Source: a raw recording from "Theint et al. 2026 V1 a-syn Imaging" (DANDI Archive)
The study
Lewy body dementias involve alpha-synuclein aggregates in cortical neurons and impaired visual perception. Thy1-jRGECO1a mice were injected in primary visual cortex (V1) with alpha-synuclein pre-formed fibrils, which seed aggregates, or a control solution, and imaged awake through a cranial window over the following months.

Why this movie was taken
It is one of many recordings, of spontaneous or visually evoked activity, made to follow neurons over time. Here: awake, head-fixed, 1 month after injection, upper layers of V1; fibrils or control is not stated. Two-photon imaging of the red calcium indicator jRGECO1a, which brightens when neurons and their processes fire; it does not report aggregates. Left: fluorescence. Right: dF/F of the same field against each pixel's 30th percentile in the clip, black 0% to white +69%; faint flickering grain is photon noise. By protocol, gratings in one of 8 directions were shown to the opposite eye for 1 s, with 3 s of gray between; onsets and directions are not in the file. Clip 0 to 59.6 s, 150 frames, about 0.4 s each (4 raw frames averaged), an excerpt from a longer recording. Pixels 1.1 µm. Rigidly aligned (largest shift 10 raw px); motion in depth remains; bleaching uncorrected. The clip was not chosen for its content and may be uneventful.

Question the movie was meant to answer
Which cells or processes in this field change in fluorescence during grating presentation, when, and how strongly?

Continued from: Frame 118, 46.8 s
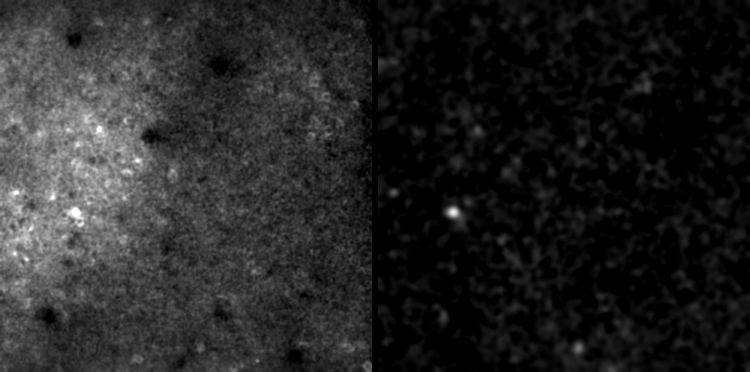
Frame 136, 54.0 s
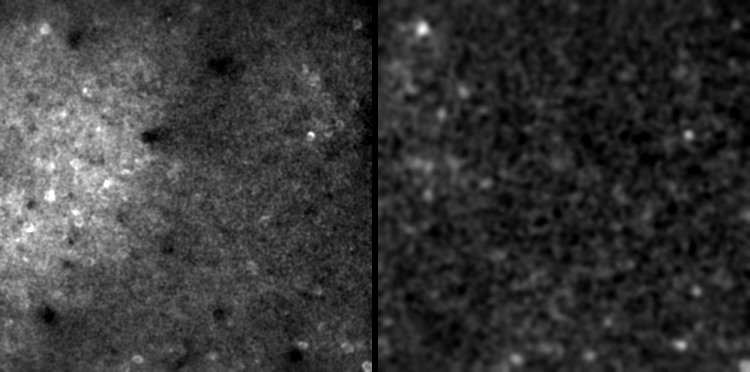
The network fires in sparse, changing sets of cells, with one more response of the dominant neuron and a field-wide loss. The dominant neuron of 46.8 s no longer stands out at 48.0 s, when another soma in the brighter region tops the dF/F scale and distant ring-shaped somata are raised. It is strong again at 50.0 and 50.4 s, with a neuropil rise at 50.4 s that comes 4.0 s after the small one at 46.4 s. It has no signal at 54.0 s.

From 51.2 to 52.0 s almost all dF/F is gone, beginning 0.8 s after the neuropil peak, as at 31.2 and 39.2 s. Bright and dim tissue lose about the same 12% while soma outlines persist, so lost light is likelier than network silencing or a change of depth. By 52.8 s several brighter-region cells and an upper soma are strong, while a lower-edge ring is weak. At 54.0 s that ring is raised and the upper soma lost, so different cells fire early and late. Two somata between them remain raised but weaker.

At 54.0 s a new upper-corner soma leads, and a distant soma active at 48.0 to 49.2 s returns, between peaks rather than with them.

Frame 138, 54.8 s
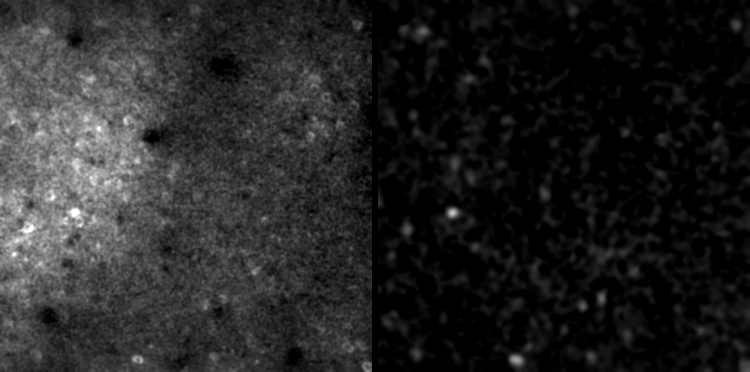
Two neighbouring neurons in the brighter region fire and then diverge while the field around them dims. Neither stands out in dF/F at 54.0 s, and both are strong at 54.4 s. By 54.8 s one has faded to a weak signal, though its soma is still outlined. The other, which touches a ring-shaped soma, is the dominant neuron, and it holds or slightly gains signal. Its rise while neuropil falls suggests continued spiking, whereas its neighbour's shorter burst is already clearing. It last responded at 50.0 to 50.4 s, so it again comes back after about 4 s.

The upper-corner leader and the distant soma both fade sharply by 54.4 s. With this indicator a loss within 0.4 s is what the end of firing should look like. The distant soma was active before the shared rise and drops out as the dominant neuron starts, so it may be suppressed by the grating or simply fire at another time. Most of the field is near or below baseline by 54.8 s, while the lower-edge ring stays raised and faint signals return beside a lower vessel. The dominant neuron's timing fits a grating response; the others cannot be assigned.

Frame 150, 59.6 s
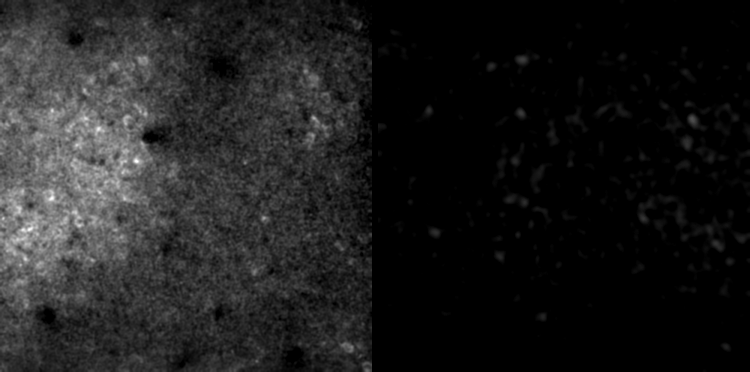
Firing passes through several neurons in turn before the field dims again, and the dominant neuron barely takes part. The leader of 54.8 s is lost by 55.6 s, when neuropil rises across the field and one of a pair of distant ring-shaped somata tops the dF/F scale. Both members remain raised at 56.4 s as neuropil falls, which fits continued firing, and one of them fades by 57.2 s.

In the brighter region, one soma climbs from a moderate signal at 56.4 s to the top of the scale at 57.2 s, but is gone by 58.0 s, when two others are strong. A bright soma nearby stays outlined throughout, so this turnover is firing. At 58.0 and 58.4 s, when its next response would be due, the dominant neuron is only weakly raised, with a small neuropil rise at 58.4 s.

Almost no dF/F remains at 59.2 and 59.6 s, although somata are still outlined. This loss again follows the neuropil rise by 0.8 s, and as earlier ones recovered, lost light is likelier than silencing or bleaching. The clip shows sparse, changing activity over a 4 s rhythm; without onset times, no cell's preferred direction can be named.

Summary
Upper-layer V1 pyramidal neurons turn spikes into calcium influx, which brightens jRGECO1a and, in Thy1-jRGECO1a mice under light anesthesia, halves within about 0.15 s afterwards [PMC6181368]. Over 59.6 s, activity stayed sparse and passed among changing sets of neurons, but under it ran a regular 4.0 s rhythm, the protocol's stimulus interval. Neuropil rose on average about 9% above baseline near 2.4, 6.4, 10.4 s and so on to 58.4 s, strongest at 38.4 s (+17%), with smaller rises between. One brighter-region soma responded with it: strongly at 2.4, 10.4, 14.4, 22.4–22.8, 26.4, 30.4, 38.0, 42.8, 46.8, 50.4 and 54.4–54.8 s, moderately at 34.4 s, and weakly at 6.0, 18.0–18.4 and 58.0 s. Other neurons fired between peaks or only once.

The whole field also lost 8 to 15% of its fluorescence at 11.2–12.0, 15.2–16.0, 27.2, 31.2–32.4, 35.2–35.6, 39.2–40.0, 44.4–44.8, 51.2–52.0 and 59.2–59.6 s, nearly always starting 0.8 s after a neuropil peak. In the deepest losses bright and dim tissue lost a similar fraction, and somata stayed sharp, so lost light explains them better than a new depth or network silencing. Real smearing by movement appears at 22.0–22.4 and 23.6 s.

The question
The movie answers this in part. About 46 of 354 active spots follow the 4 s cycle beyond chance. Of these, 29 rise more than the field; the dominant soma averages about +30% at the peak and near 0% between, and a lower-edge soma about +40%. Seventeen rise less than the field or fall. Grating recordings of two other mice show the same field rhythm, while black-screen recordings of this mouse and another do not. The rhythm is therefore probably evoked by the gratings, directly or through stimulus-linked arousal or movement.

Onsets and directions are missing, so response delay and tuning cannot be read. The rhythm does not show which of the off-cycle events were evoked, and no fibril effect can be inferred.

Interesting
1. The dominant neuron responds in most cycles while close neighbours stay quiet. It could be broadly tuned, unusually excitable or linked to the animal's state. I am confident that it is one cell locked to 4 s, less sure of the cause. Stimulus times with running and pupil records would test this.

2. A ring-shaped soma in the distant cluster averages about +28% before each neuropil peak and about -2% after it. Suppression by gratings or firing to gray could do this, and a small shift in depth at each grating is not excluded. Volumetric imaging with stimulus times would separate these.

3. The field-wide losses usually begin and recover in the lower field first. A movement that disturbs the light path is a moderate guess; equally abrupt drops occur with a black screen in this mouse, so gratings are not needed for them. A calcium-insensitive fluorophore imaged alongside, with body tracking, would tell.

4. Small bright spots in the brighter region persist with little dF/F. They could be indicator in lysosomes, known for jRGECO1a in V1 and in these mouse lines [PMC4846379; PMC6181368], or strongly expressing processes or cells. I am unsure. High-resolution stacks followed by LAMP1 staining would tell; phospho-synuclein staining would show any link to aggregates.

